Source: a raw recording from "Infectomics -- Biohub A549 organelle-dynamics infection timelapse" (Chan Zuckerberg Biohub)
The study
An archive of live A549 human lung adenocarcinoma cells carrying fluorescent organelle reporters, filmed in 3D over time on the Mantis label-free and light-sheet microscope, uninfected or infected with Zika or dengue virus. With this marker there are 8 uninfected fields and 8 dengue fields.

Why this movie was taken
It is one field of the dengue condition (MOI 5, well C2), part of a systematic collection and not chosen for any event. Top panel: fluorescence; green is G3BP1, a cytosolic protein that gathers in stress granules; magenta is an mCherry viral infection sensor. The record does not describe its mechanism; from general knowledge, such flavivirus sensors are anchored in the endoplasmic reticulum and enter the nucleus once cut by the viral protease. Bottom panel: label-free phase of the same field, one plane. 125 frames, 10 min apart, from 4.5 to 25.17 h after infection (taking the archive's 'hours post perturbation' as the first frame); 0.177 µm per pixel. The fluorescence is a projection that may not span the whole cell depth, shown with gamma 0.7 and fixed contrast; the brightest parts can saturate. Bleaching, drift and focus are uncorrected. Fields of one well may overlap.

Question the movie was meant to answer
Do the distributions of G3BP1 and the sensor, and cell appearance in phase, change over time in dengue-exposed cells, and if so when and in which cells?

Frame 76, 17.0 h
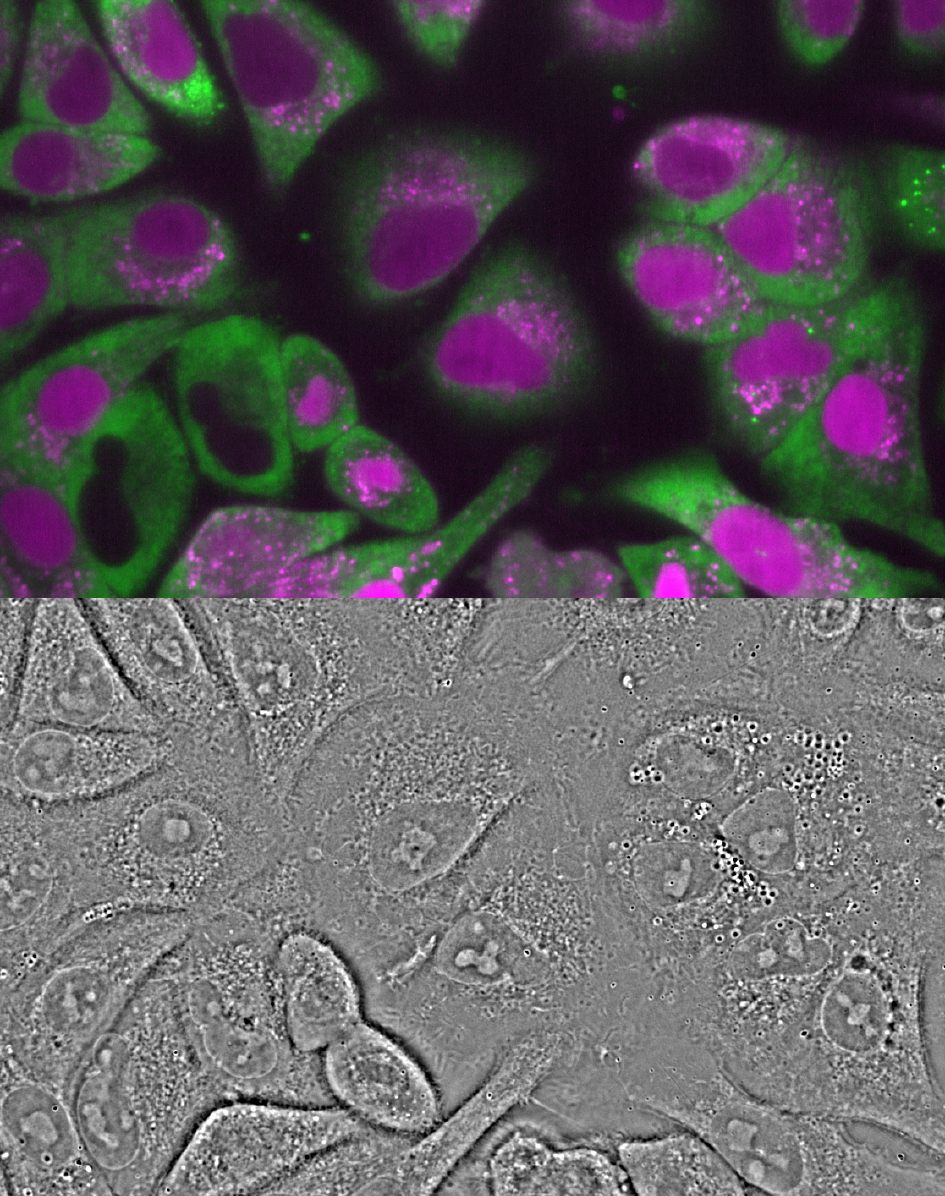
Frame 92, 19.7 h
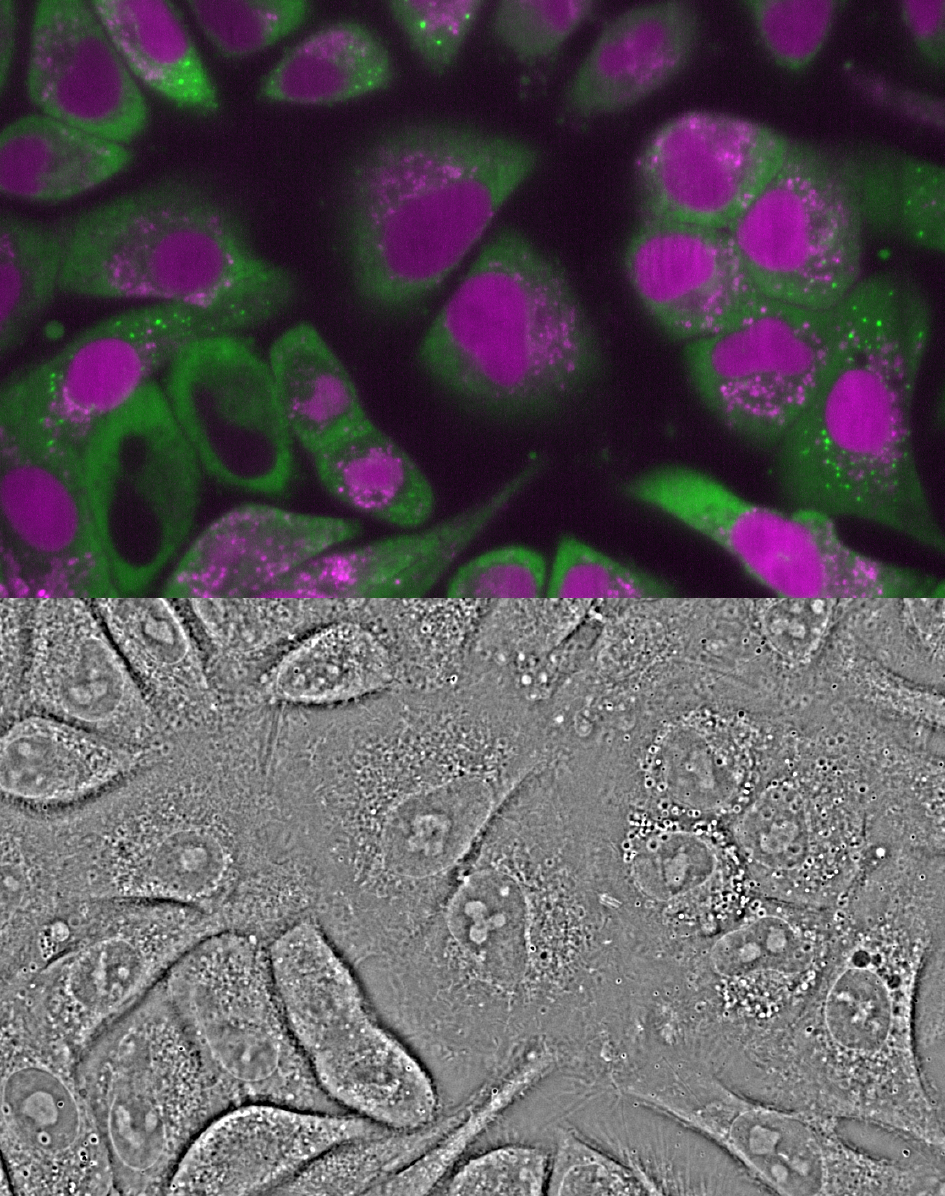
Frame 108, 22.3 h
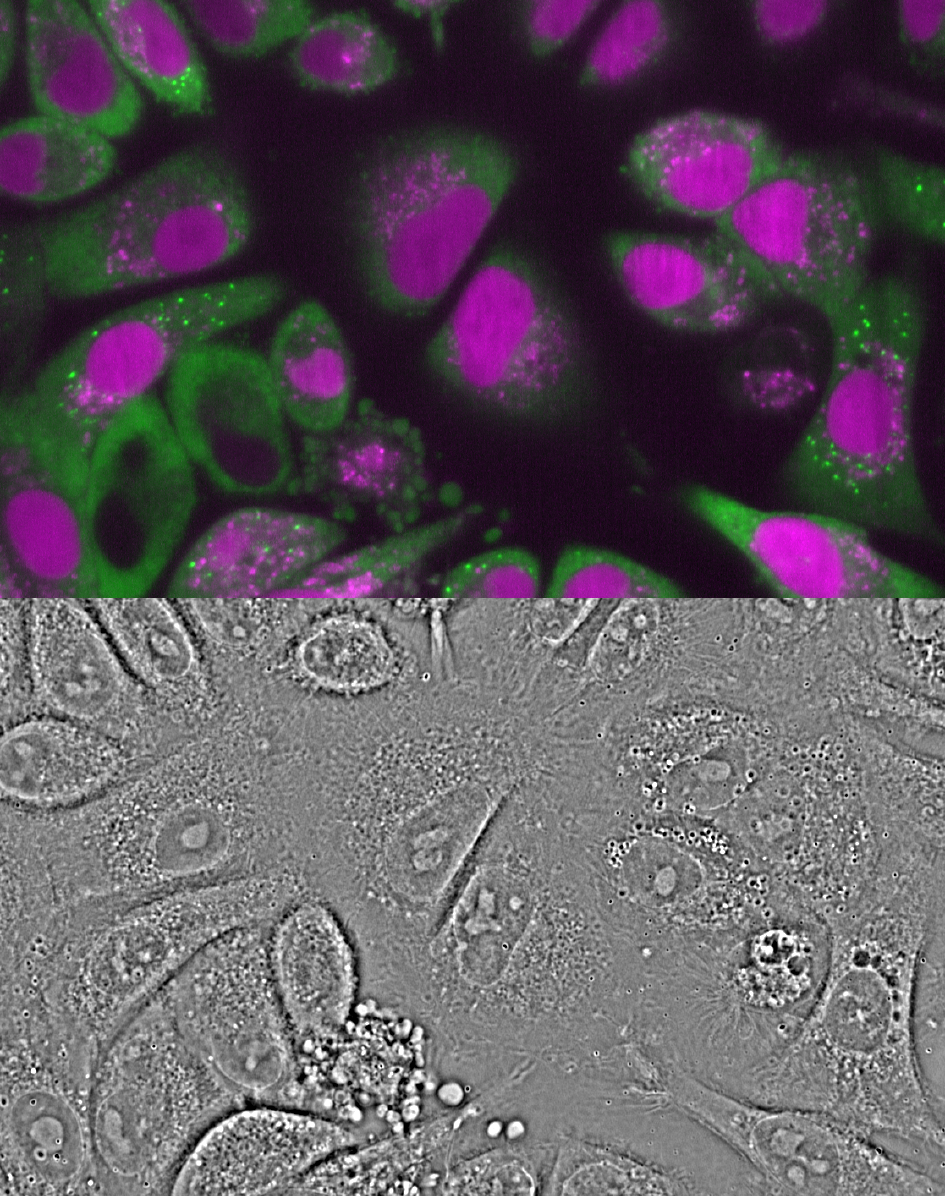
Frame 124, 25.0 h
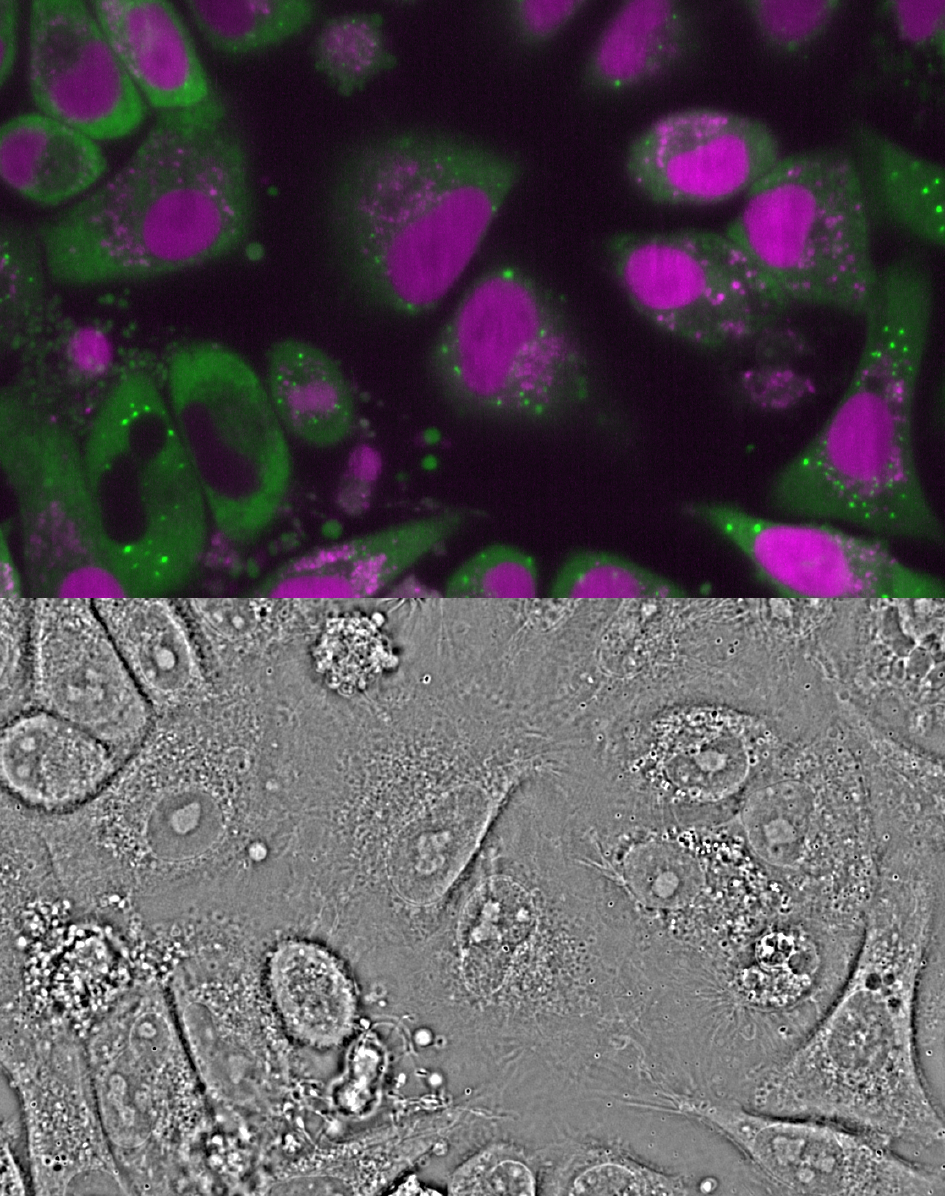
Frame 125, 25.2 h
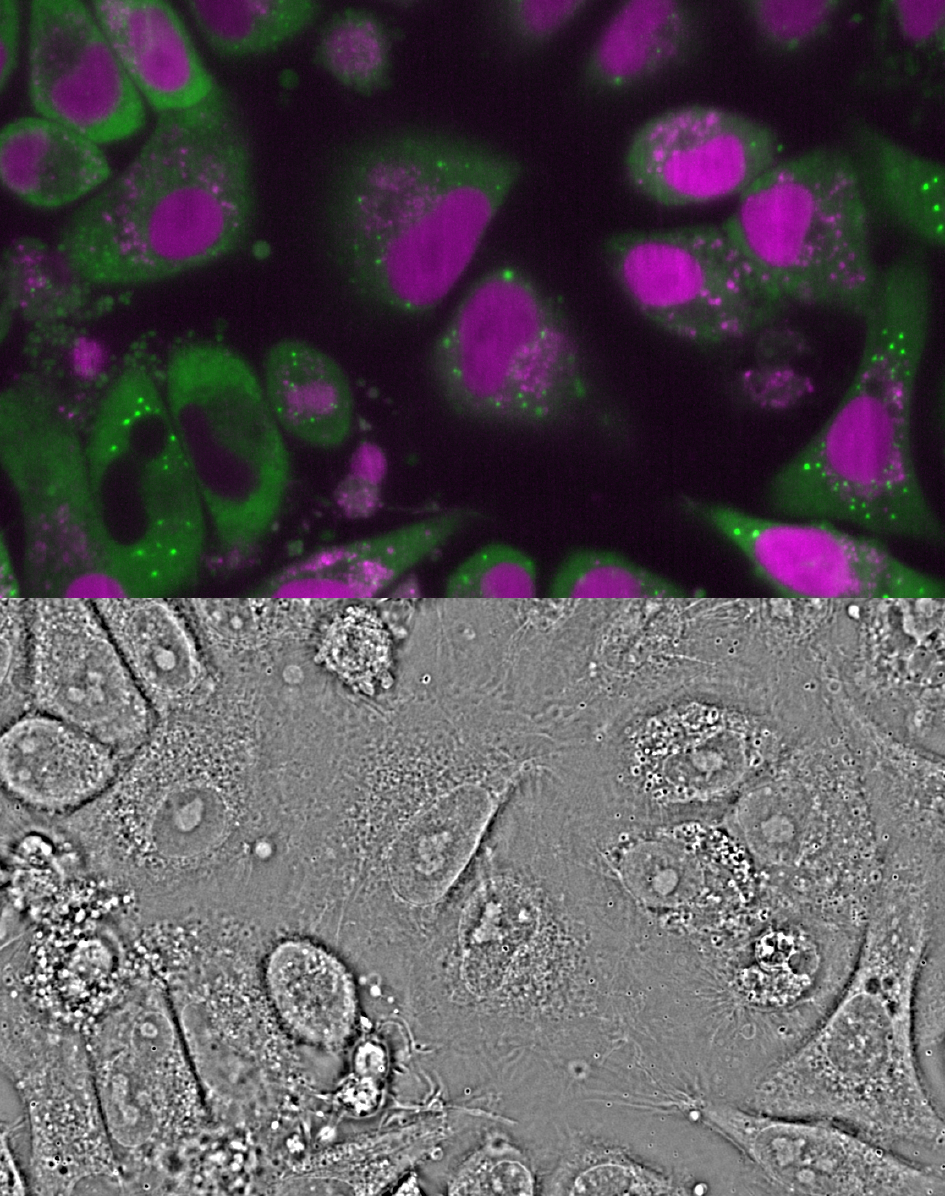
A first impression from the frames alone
G3BP1 granules form in peripheral cytoplasm, away from the sensor-rich zone beside the nucleus. Seen: in the vacuolated cell, spots first gather in the lower lobe at about 18.0 h, then form a second group in the upper lobe by 18.7 h, while most sensor puncta lie along one side of the nucleus. The two populations stay largely apart for seven hours. In the G3BP1-bright cell, the few late spots lie in the tapering end, where diffuse G3BP1 is strong and sensor puncta are few. Known: flaviviruses concentrate replication on perinuclear ER and can interfere with granule assembly. Inference: condensation may be blocked, or G3BP1 and mRNA scarce, in the remodelled perinuclear zone. Simple crowding by organelles could do the same.

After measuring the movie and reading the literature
Granules do not stay away from the nucleus
In one dengue-exposed cell, G3BP1 granules appeared all over the cytoplasm within ten minutes and were later found closer to the nucleus and among the sensor spots, so they were not kept apart from that zone as first thought.

Untested first: no 3D positions, replication marker, microtubule perturbation or arsenite control is available, so no mechanism is shown. The onset-aligned test also came out against my first, wider claim of a general inward shift (5 of 13 cells).

The first reader proposed that G3BP1 granules form in the periphery and stay apart for seven hours from the sensor-rich zone, perhaps because dengue-remodelled membranes block condensation. The granules are real; in the named vacuolated cell the lasting separation is not.

That cell has almost no granules until frame 80 and thirty at frame 81 (17.8 h), with the cytoplasm above, beside and below the nucleus filling in the same ten-minute step. At onset, distance from the nucleus (7.1 against 6.8 µm expected) and sensor rank (0.43 against 0.46) are not significant, though the first two frames together lean outward. By frame 88 granules are nearer than expected (4.6 against 6.4 µm), as at frame 125 (4.4 against 7.6), and the share in the sensor-richest third rises from 0.20 to 0.56. Early tracks drift inward (29 of 36), but late ones barely (27 of 46), and track sensor rank hardly changes: later granules tend to be born in the sensor zone. Expectations here are corrected for poorer detection in that zone. Projection along depth could still produce some apparent overlap.

The bright cell does carry two or three late granules in its tapering end, too few to test.

Elsewhere the evidence is mixed on the sensor and negative on the periphery. In 52 cell-frames from three C2 movies, 8 show significant sensor avoidance and 6 enrichment, while 40 have granules nearer the nucleus than null. At onset, 11 of 16 cells lean sensor-poor, and later 7 of 13; only 4 of 16 and 4 of 13 lie farther out. These tests use rough outlines, no detection correction, and one well. One B2 cell lacking the sensor shows juxtanuclear granules, so that layout does not need it. Sensor puncta beside the nucleus occur in both uninfected movies, so they cannot stand for viral membranes. Granule density climbs in four of four dengue movies and in neither of two uninfected ones.

Small foci forming throughout the cytoplasm and gathering by the nucleus along microtubules is described for drug-induced stress granules. One cell here follows that course; many others were juxtanuclear at first detection. Stress-granule identity and infection as trigger are inferred. Zika work places G3BP1 at replication sites, also against simple exclusion. Huh7 cells showed no granules with dengue by fixed staining, unlike these A549 cells, but that was not the proposed finding.

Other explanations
1. Condensation blocked in a virus-remodelled zone (about 5%). For: sensor rank slightly below null at onset in 11 of 16 cells; first two frames of the vacuolated cell lean outward. Against: later granules crowd that zone in this cell; sensor puncta lie beside the nucleus in 2 of 2 uninfected movies, so they do not mark replication membranes.
2. Organelle crowding or low G3BP1 there (about 10%, as a weak bias in some cells). For: the same weak lean, and bright diffuse G3BP1 in the lobes before onset. Against: the null is weighted by diffuse G3BP1; no consistent effect.
3. Detection masking by sensor signal (about 10% as sole cause of the lean; likely contributor to the visual impression). For: synthetic spot recovery 0.59-0.82 in the sensor-rich third vs 0.81-0.96 in the poorest third.
4. Bleed-through or focus makes the spots. Against: crosstalk filter leaves 30-41 of 34-47 spots in frames 81-89; the frame-75 glitch gives 7.
5. Projection: granules above or below the nucleus or puncta collapse onto one plane, so apparent sensor-zone overlap, and part of the nearness, could be projection. Not excluded; a lasting separation in 2D would have survived only if real in 2D.
6. Shape change after neighbour death. Against: distance is already low at frames 88-92, before rounding at about 100.

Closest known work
Nearest: PMC3216988 (passages opened), arsenite/darinaparsin in HeLa: small granules form throughout the cytoplasm, then coalesce near the nucleus via microtubules, with live G3BP imaging. Same: scattered onset then juxtanuclear layout in our one cell. Differs: drug stress. What is left as new: only an instance in a dengue-exposed A549 cell.
PMC3132543 (passages opened): review; same sequence, not viral.
PMC5225315 (passages opened): no stress granules detectable in DENV-infected Huh7 by fixed staining; mentions an earlier finding of few sporadically oscillating granules. Differs: cell line; granules are common here.
PMC6613768 (passages opened): Zika in Huh7; about 10% of infected cells have granules, and G3BP1 colocalises strongly with replication markers. Different virus and cell.
PMC8857493 (search opening only): flavivirus recruits VCP-NPL4 to disassemble granules.
PMC5066959 (search opening only): rabies granules closely connected to viral factories.
PMC3873964 could not be opened.

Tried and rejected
A permissive whole-frame count picked up background; replaced by a filtered count. A first spatial test used a nucleus outline that swallowed perinuclear puncta; redone (a check gave no output). Bright-cell automatic scoring failed on edge and rim peaks. I first claimed an inward shift as general; the onset-aligned test gave 5 of 13, so it is limited to the vacuolated cell. In 52 cell-frames, 5 were significantly farther from the nucleus than null, 3 of them one outline in other5 (near row 378-392, column 813-823) that may merge a sensor-negative neighbour. Outlines in checks are automatic and can merge neighbours or debris.

